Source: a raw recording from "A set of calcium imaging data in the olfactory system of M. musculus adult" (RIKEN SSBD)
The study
In vivo two-photon GCaMP imaging of the adult mouse olfactory system (sensory neuron cell bodies, their axon terminals in glomeruli, mitral/tufted cells), comparing activity during nasal airflow and during odors at several dilutions.

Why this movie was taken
It is one trial of a series, not chosen for what it shows. The mouse is tracheotomized, with artificial sniffing (one cycle per 0.6 s, inferred). GCaMP3 reports calcium in mitral/tufted cells, inferred to be dendrites in glomeruli. Odor: ethyl hexanoate 1:100 (inferred from the file label) for 12 s; onset near 55 s is inferred from signal timing in sampled trials of the series, not recorded. Both panels show the same 453 x 24 µm strip, 0.66 µm per pixel. Top: fluorescence (gray). Bottom: dF/F against the mean of 48-53 s: black no change, red +30%, yellow +80%, white +150% or more, blue -25%, cyan -50%; 4 µm blur, detector offset not subtracted. 272 frames, 0.103 s apart, each the mean of 3 scans, cover 48.0-75.8 s of an 81 s recording. No motion or bleaching correction, so movement or drift can mimic signal changes.

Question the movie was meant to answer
Does calcium along this strip change around the odor exposure or with the sniff cycle, and if so where, when and in which direction?

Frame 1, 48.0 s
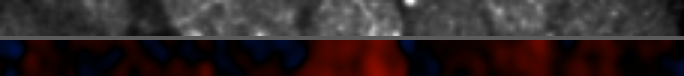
The strip most likely crosses several glomeruli of the olfactory bulb, where axons from sensory neurons sharing one odorant receptor release glutamate onto the dendritic tufts of mitral and tufted cells. GCaMP3 in those tufts reports calcium entering through voltage-gated channels and NMDA receptors, smoothed over a few hundred milliseconds. The textured bright territories, tens of micrometres wide, are probably tuft neuropil; the darker gaps probably hold unlabelled juxtaglomerular cells or vessels. Local interneurons inhibit both the sensory terminals and the tufts, so an odor can excite one glomerulus and suppress another.

Because the trachea bypasses the nose, a pump draws air through it about every 0.6 s. In other work airflow without odor is thought to drive sensory neurons at least partly by mechanosensation (PMC7378796). The trial asks what ethyl hexanoate, expected near 55 s, adds to that rhythm.

For now the bulb is in its pre-odor state, but not silent: one territory about 65 µm wide in the middle of the strip sits about 10% above its own baseline mean, up to 17% at its brightest, a narrower one further along is about 7% up, and the rest lies near zero. The match to a glomerulus-sized territory favours shared input to its tufts, perhaps the peak of a sniff, but one frame cannot establish rhythm or exclude movement.

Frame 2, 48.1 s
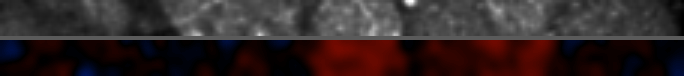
The tufts in the middle territory keep their raised calcium, still about 11% above baseline and now more even across its width. Because this frame averages a separate set of scans, that persistence argues against detector noise. It also fits GCaMP3, whose fluorescence took about 0.22-0.25 s to decay in heart muscle cells (PMC4630588), so a calcium rise should outlast one 0.1 s step.

The weakly raised territory further along has strengthened to nearly the same level, about 9%, with a fainter rise of about 5% in the neuropil between it and the middle territory, while the tissue beyond it stays near zero. If these glomeruli follow the sniff, their tufts are probably near their peaks together, as expected when one inhalation drives sensory axons of different receptor types at once. One step of about a sixth of a cycle cannot separate that from frame-to-frame flicker or a small tissue shift; a return every 0.6 s would.

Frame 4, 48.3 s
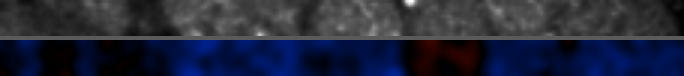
The tufts are losing calcium signal, as they would on the falling side of a sniff-locked cycle. The middle territory drops from its raised level to near its mean in about 0.1 s, then about 6% below it, while the broad territory before it and the neuropil at the far end dip first. Because the baseline averages several cycles, these dips of roughly 5-9% are probably troughs between sniffs and need not mean active inhibition.

The neuropil just beyond the middle territory, about 50 µm wide, keeps a weak rise of 3-4% while the narrower territory falls. It therefore looks like a separate glomerulus with later or longer input, perhaps set by its receptor type and local inhibition.

The speed calls for caution: this fall is about as fast as GCaMP3 allows, and so widespread a dip could partly be a focus shift from breathing-like pressure or pulse. Outlines hold in place, which argues only against sideways movement.

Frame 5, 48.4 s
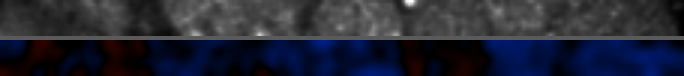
The territories are now probably at slightly different phases of the same slow rhythm. Tufts in the broad territory before the middle one, among the first to dip, are already climbing back, from about 9% to 4% below their mean, and the dim neuropil at the near end of the strip has returned to it. The middle territory stays about 6% low, and the separate territory just beyond it loses most of its weak rise. The neuropil farther along stays about 7% low.

Different directions in neighbouring territories weaken the idea that one uniform focus shift explains the earlier dip, although uneven tilt or pulsation of the tissue could still contribute. If these are calcium changes, the glomeruli that dipped first are recovering first, as expected if sensory input and local inhibition give each its own latency. The changes are only slightly larger than flicker, so this ordering stays provisional until it repeats at the next sniff, around 48.6-48.7 s.

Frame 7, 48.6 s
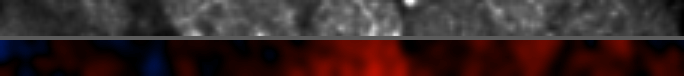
The middle glomerulus appears to have been driven again: its tufts reverse from about 6% below their mean to 7% above it in one step, then reach about 14%, with the brightest part above 20%. This is the return expected about 0.6 s after the raised state at the start, and it supports sniff-locked input while only airflow should be present. Its sensory axons probably release glutamate together, depolarising the shared tufts and letting calcium in.

The narrower territory climbs with it, from about 8% below to 8% above its mean, and the far-end neuropil swings from about 7% below to 5% above. The broad territory, which began to recover first, reaches only about 2% above its mean, so its airflow drive is weaker. Most territories therefore share this rise, as one inhalation arriving at several glomeruli would produce; two cycles are still few.

The middle rise stops at the glomerulus border and its internal processes brighten in place, favouring calcium; pump-locked focus movement remains possible.

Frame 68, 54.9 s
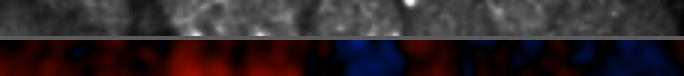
The tufts of the broad territory may be starting to respond to the odor. Their calcium steps from about 1% to 8% above baseline in one frame, up to 18% locally, at the phase when it is normally in its trough; one cycle earlier it lay about 3% below. Near-end tufts lift slightly too. Odor onset is inferred near 55 s, so ethyl hexanoate may be reaching receptors feeding these glomeruli. The step is no larger than an airflow peak, so one frame cannot establish that; the rise should outlast the next trough.

Until now airflow alone has paced the bulb: over ten cycles the middle and narrower glomeruli rose and fell by about 9% each way every 0.6 s, the broad one by 6% and the far-end neuropil by 4%, while near-end tufts barely moved. The middle one peaked again at 54.6-54.7 s and is now about 4% low. Its opposite direction to the broad territory argues against a uniform focus shift, though uneven tissue movement remains possible. The territory just beyond it drifted up to about 14% near 54.2 s and held its rise after the middle one fell in this cycle, supporting separate, later or longer input.

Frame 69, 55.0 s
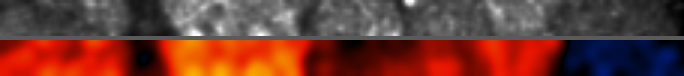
The odor response now appears to be recruiting most glomeruli along the strip, each to a different degree. Tufts in the broad territory, among the first to rise, jump from about 8% to 47% above baseline. The near-end neuropil jumps to about 30% and the narrower territory to 28%, with a rise to about 20% just beyond the middle one. Ethyl hexanoate at 1:100 is probably strong enough to engage several receptor types, with the broad territory's sensory axons releasing glutamate earliest or most strongly.

The middle glomerulus climbs only from its dip to about 10% above its mean. That comes before its next expected airflow peak, near 55.2-55.3 s, so it probably also receives odor drive.

The far-end neuropil stays about 6% low, within its usual sniff trough, so new inhibition is not shown. Its sharp border with the rising narrower territory, and the flat dark gap before the broad one, favour glomerulus-specific calcium over a focus shift. Whether these rises outlast a sniff remains to be seen.

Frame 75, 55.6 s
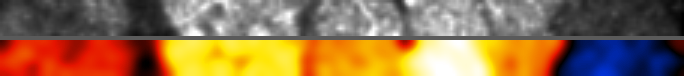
The odor response now outlasts a sniff cycle, with the glomeruli following different time courses. Near-end tufts fall from about 30% to 8%, then recover by 55.6 s; those in the broad territory peak near 75% at 55.1-55.2 s, ease to about 50%, then climb past 80%. These rises return about 0.6 s apart, suggesting each inhalation delivers a fresh odor pulse. The middle glomerulus peaks later, at 55.3 s, near 70%, far above its airflow peaks, so its odor drive is strong.

Tufts just beyond it overtake all others, climbing to roughly 130% by 55.4 s and holding through the others' trough. This supports the later, longer input proposed before; slow GCaMP3 decay or sustained tuft depolarization could help bridge the sniffs.

The far-end neuropil instead sinks to about 12% below its mean, deeper than its pre-odor troughs, and skips its usual airflow peak near 55.3 s. Losing the rhythm as well as the level makes odor-evoked suppression more likely, probably through interneurons driven by active glomeruli, though a local focus change remains possible.

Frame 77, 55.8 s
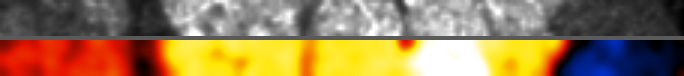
The second odor-laden sniff is now driving the later glomeruli to their peak, repeating the order of the first. Tufts of the broad territory have already passed their peak of about 96% when the middle glomerulus climbs from about 60% to 80-85% in one step, then slows near 90%; the narrower territory rises with it. In the first odor cycle the middle one also peaked about 0.1 s after the broad one, so the lag now has a repeat. Their receptors may differ in sensitivity to ethyl hexanoate, so weaker-driven axons take longer to recruit their tufts; the middle glomerulus now peaks nearly as high as the broad one, however, so slower local circuitry is an alternative.

Both later glomeruli exceed their first odor peaks, probably because calcium and slow GCaMP3 signal had not cleared before this sniff added more. Tufts just beyond the middle one reach 150% or more, where the change display saturates, and their raw fluorescence is still rising.

The far-end neuropil stays about 10% below its mean while its neighbour peaks, consistent with suppression.

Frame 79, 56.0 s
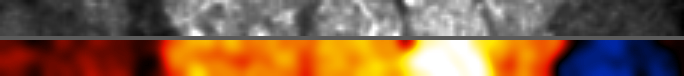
The glomeruli are coming off the second odor-laden sniff, probably because odor delivery pauses between inhalations: sensory axons release less glutamate, tufts repolarize, and calcium is pumped out. Near-end tufts decline first and furthest relative to their response, from about 32% to 22% and then 14%. The broad territory drops from about 90% to 55%. The middle glomerulus falls less at first, from about 92% to 82%, then reaches 65%, again lagging the broad one, while the narrower territory sinks to roughly 53%.

The tufts just beyond the middle one remain near or above the display limit, but their raw fluorescence, which is not saturated, has just turned down by a few percent. They again outlast their neighbours, supporting longer input.

Fluorescence falls by a similar 14-18% in the four declining territories, rapidly for GCaMP3, so a focus shift may contribute. The far-end neuropil stays steady at about 10% low, arguing against a strip-wide shift and for persistent suppression.

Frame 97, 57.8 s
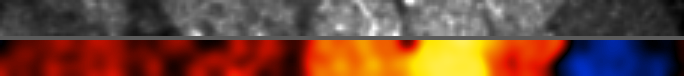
The glomeruli are now reshaping their odor responses separately while staying locked to the sniff. Broad-territory tufts peaked near 100% at 56.2 s, then lost height with every inhalation, to about 80% and 50%, and fall to 15% between sniffs. Those just beyond the middle glomerulus drop from 150% or more to about 105% at peak, now with a clear trough near 70%. Sensory-neuron adaptation, depression or presynaptic inhibition of axon terminals, and growing interneuron inhibition could all contribute. In other work tuft output can adapt to repeated odor while the sensory input stays relatively stable (PMC8474650).

The middle glomerulus still reaches about 80%, while near-end tufts have strengthened from about 30% to 45%, so bleaching or a uniform loss of odor cannot explain the pattern.

Each cycle sweeps across the territories: near-end and broad tufts peak at 57.4 s, the narrower territory at 57.5 s, and the middle and adjacent ones at 57.6-57.7 s. Under airflow alone the broad, narrower and middle ones peaked within about 0.05 s of each other; odor has moved the broad peak about 0.1 s earlier in the sniff and spread the three over about 0.2 s. Odor thus adds a timing difference between glomeruli, probably through receptor-specific drive and local inhibition. The later ones are now stronger than the broad one, so weaker drive does not readily explain their lag. The far-end neuropil stays about 11% low throughout, consistent with sustained suppression.

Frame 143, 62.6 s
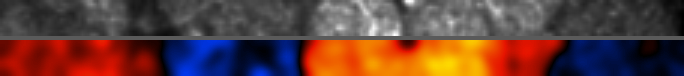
The broad territory has switched from odor excitation to suppression while its neighbours are still being driven. Its tufts, which cycled between about 15% and 50% near 57.8 s, shrank sniff by sniff, crossed their mean near 59.8 s and now stay about 10% below it, with a ripple of only about 2%. Adaptation or spike failure in its sensory axons, which responded among the first, could remove the rhythm; falling below baseline suggests added interneuron inhibition or loss of the airflow-driven input present before odor. In other work sensitive glomeruli tend to be the ones whose output declines at high concentration, which modelling ascribes to inhibition from other glomeruli (PMC11908152). Slow focus drift or bleaching could deepen the dip.

The other glomeruli remain sniff-locked, so odor delivery has not failed. Near-end tufts swing from about 15-20% to 50%, while the middle glomerulus and its later neighbour peak lower than before, near 57% and 67-78%. The order persists: near-end tufts peak at 62.3 s, narrower at 62.4 s, middle and adjacent around 62.5 s.

The dim gap between the near-end and broad territories rose slowly to about 25% near 59 s, almost without sniff rhythm, and has eased to about 14%; it may hold juxtaglomerular processes that integrate over many sniffs. The far-end neuropil eases only slightly, from about 11% to 8% low.

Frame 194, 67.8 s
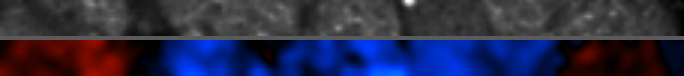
The odor drive has ended along the whole strip, probably because delivery stopped near 67 s, 12 s after the inferred onset. The middle glomerulus and its later neighbour, still peaking near 47% and 35% at 66.7-66.8 s, are around baseline by 67.2 s and then sink to 16-18% below it; the narrower territory follows after a small last peak near 67.1 s. The middle one misses the peak due near 67.3 s, so even the airflow rhythm is absent for now. Adapted sensory axons, lingering interneuron inhibition or calcium-activated potassium currents in the tufts could produce this undershoot.

Near-end tufts, which swung between about 20% and 53% until 66.5 s, drop to 5% at 67.4 s and recover only to about 10%. Their drive has therefore ended too, and they alone show no undershoot among the excited glomeruli. The broad territory remains about 11% low without rhythm.

The far-end neuropil climbs from about 10% low to near its mean in the same 0.3-0.4 s as its neighbours fall, and reaches about 4% above it at 67.8 s, a possible return of its sniff peak. That coincidence fits release from lateral inhibition. These opposite directions argue against uniform bleaching, but not against uneven focus drift.

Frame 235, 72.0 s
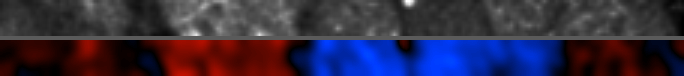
The broad-territory glomerulus has escaped suppression and follows the sniff again, while the later glomeruli stay low. Its tufts sat about 11% below their mean until 69.8 s, then began to rise, with sniff peaks growing from about -4% at 70.1 s to 3%, 8% and 16% at 71.9 s; the last swing starts near -3% and already exceeds its pre-odor size. Its sensory axons were among the first recruited by odor and lost their rhythm first, so they may be sensitive axons recovering as odor clears. Residual odor may drive them; fading or rebound from interneuron inhibition is an alternative.

The middle glomerulus, its later neighbour and the narrower territory remain about 20% low, but not all are silent: the narrower one keeps a sniff rhythm of about 3-4% each way, less than half its pre-odor size, and the middle one regains about 2-3% after 70 s. Airflow therefore still reaches them weakly. So long a deficit makes tuft potassium currents a weaker explanation than adapted axons or prolonged inhibition. Near-end tufts have eased to about 5%.

The far-end neuropil rises and falls with the sniff again, by about 5% around its mean, after a single stronger peak of 17% at 69.0 s. Its recovered rhythm supports release from suppression.

The broad glomerulus brightens within stable borders, arguing against uniform bleaching or sideways movement; uneven focus drift could still deepen its neighbours' deficit.

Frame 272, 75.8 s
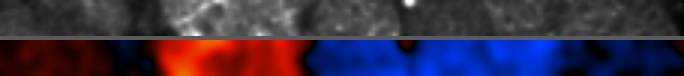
The broad-territory glomerulus has strengthened further and is levelling off more than 8 s after odor drive to its neighbours ended. Its sniff peaks grew from about 16% at 71.9 s to 33% at 73.1 s and 41-44% from 73.7 s on; in the last cycle it swings from 22% above baseline at 75.2-75.3 s to 42% at 75.5-75.6 s, then falls to 25%. The rise takes about 0.2-0.3 s, and the peak keeps the sniff phase seen at 71.9 s, close to that of the pre-odor rhythm. A raised trough beneath the rhythm suggests calcium or slow GCaMP3 signal carrying over between sniffs, or tonic depolarization.

Residual ethyl hexanoate at falling concentration could now drive sensitive axons that a stronger dose had silenced; declining inhibition or rebound excitation could add to it.

The middle glomerulus, its later neighbour and the narrower territory stay about 17-19% low on average. The middle one again follows the sniff, by about 5% each way, half its pre-odor size, and the narrower one by about 3-4%; only the later neighbour stays almost flat. Airflow drive is thus returning on top of a lasting deficit. Near-end tufts stay 5-9% raised, and far-end neuropil follows the sniff around its mean. A slanting process in the broad territory brightens most, to about 60%, perhaps from stronger local calcium, though focus drift may contribute.

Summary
Sensory axons sharing a receptor drive mitral/tufted tufts in each glomerulus, while local interneurons restrain them; GCaMP3 reports the resulting tuft calcium. Before odor, the middle and narrower glomeruli rose and fell by about 9% each way with every 0.6 s sniff, and the broad one and far-end neuropil by 4-6%. From 54.9-55.0 s most glomeruli responded: broad and near-end tufts first, the middle one and its later neighbour peaking after them, and the neighbour exceeding 130% by 55.6 s. Calcium then rose and fell with each sniff, probably as each inhalation delivered odor. Far-end neuropil instead sank about 10% and lost its rhythm. The responses then diverged: near-end tufts strengthened to peaks of 45-53% and kept their rhythm until about 67 s, whereas the broad territory weakened from 56.2 s, crossed its mean near 59.8 s and stayed about 10% low. Adaptation or spike failure in its axons, or inhibition from other glomeruli, could explain this. After about 67 s the middle, later and narrower glomeruli fell to about 20% below baseline and stayed low, while the broad one regained its rhythm from about 70 s and reached 41-44% by 73.7 s.

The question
Yes, with calcium as the likely cause. Calcium changes around the inferred odor onset are clear: most glomeruli rise from 54.9-55.0 s and far-end neuropil falls, with sharp territorial borders. Sniff-locked modulation is also clear, before odor (middle, narrower, broad, far end) as well as during it; only near-end tufts show almost none before odor. Odor changes the timing: the broad territory's peak moves about 0.1 s earlier in the sniff and the middle one slightly later, so peaks close together under airflow are spread over about 0.2 s. Opposite signs in neighbouring territories (62.6, 75.8 s), sub-micrometre sideways drift, and the same sequence in three further trials of this strip argue against chance movement or bleaching. Small pump-locked or uneven focus changes could still alter the airflow rhythm and the dips. Odor timing and identity are inferred.

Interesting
1. The broad glomerulus goes from excitation to suppression, then to a growing sniff-locked response after odor. Sensitive axons may fail at high dose and recover as residual odor clears. Inhibition by other glomeruli is an alternative: in other work sensitive glomeruli often lose output at high concentration (PMC11908152), and output can adapt while input stays relatively stable (PMC8474650). The sequence is certain and repeats in other trials; the cause is not. Image its axon terminals and tufts together across dilutions and clearance times.

2. The middle glomerulus loses its airflow rhythm when odor ends, regains it weakly after about 70 s and reaches half its pre-odor size by 73-76 s, while its calcium stays about 20% low; its later neighbour stays nearly flat. Its axons may be adapted, including to mechanical input, or its tufts may be inhibited. Fairly sure, since the weak rhythm repeats across trials. Compare axon and tuft calcium, with and without local GABA receptor block.

3. Far-end neuropil is suppressed and loses its airflow rhythm throughout the odor, is released within about 0.4 s as its neighbours fall near 67 s, and then follows the sniff again, with one peak of 17% at 69.0 s. This could be lateral inhibition and release. Moderately sure; local focus change remains possible. Repeat with a calcium-insensitive reference fluorophore, then silence the neighbouring glomeruli or the interneurons.

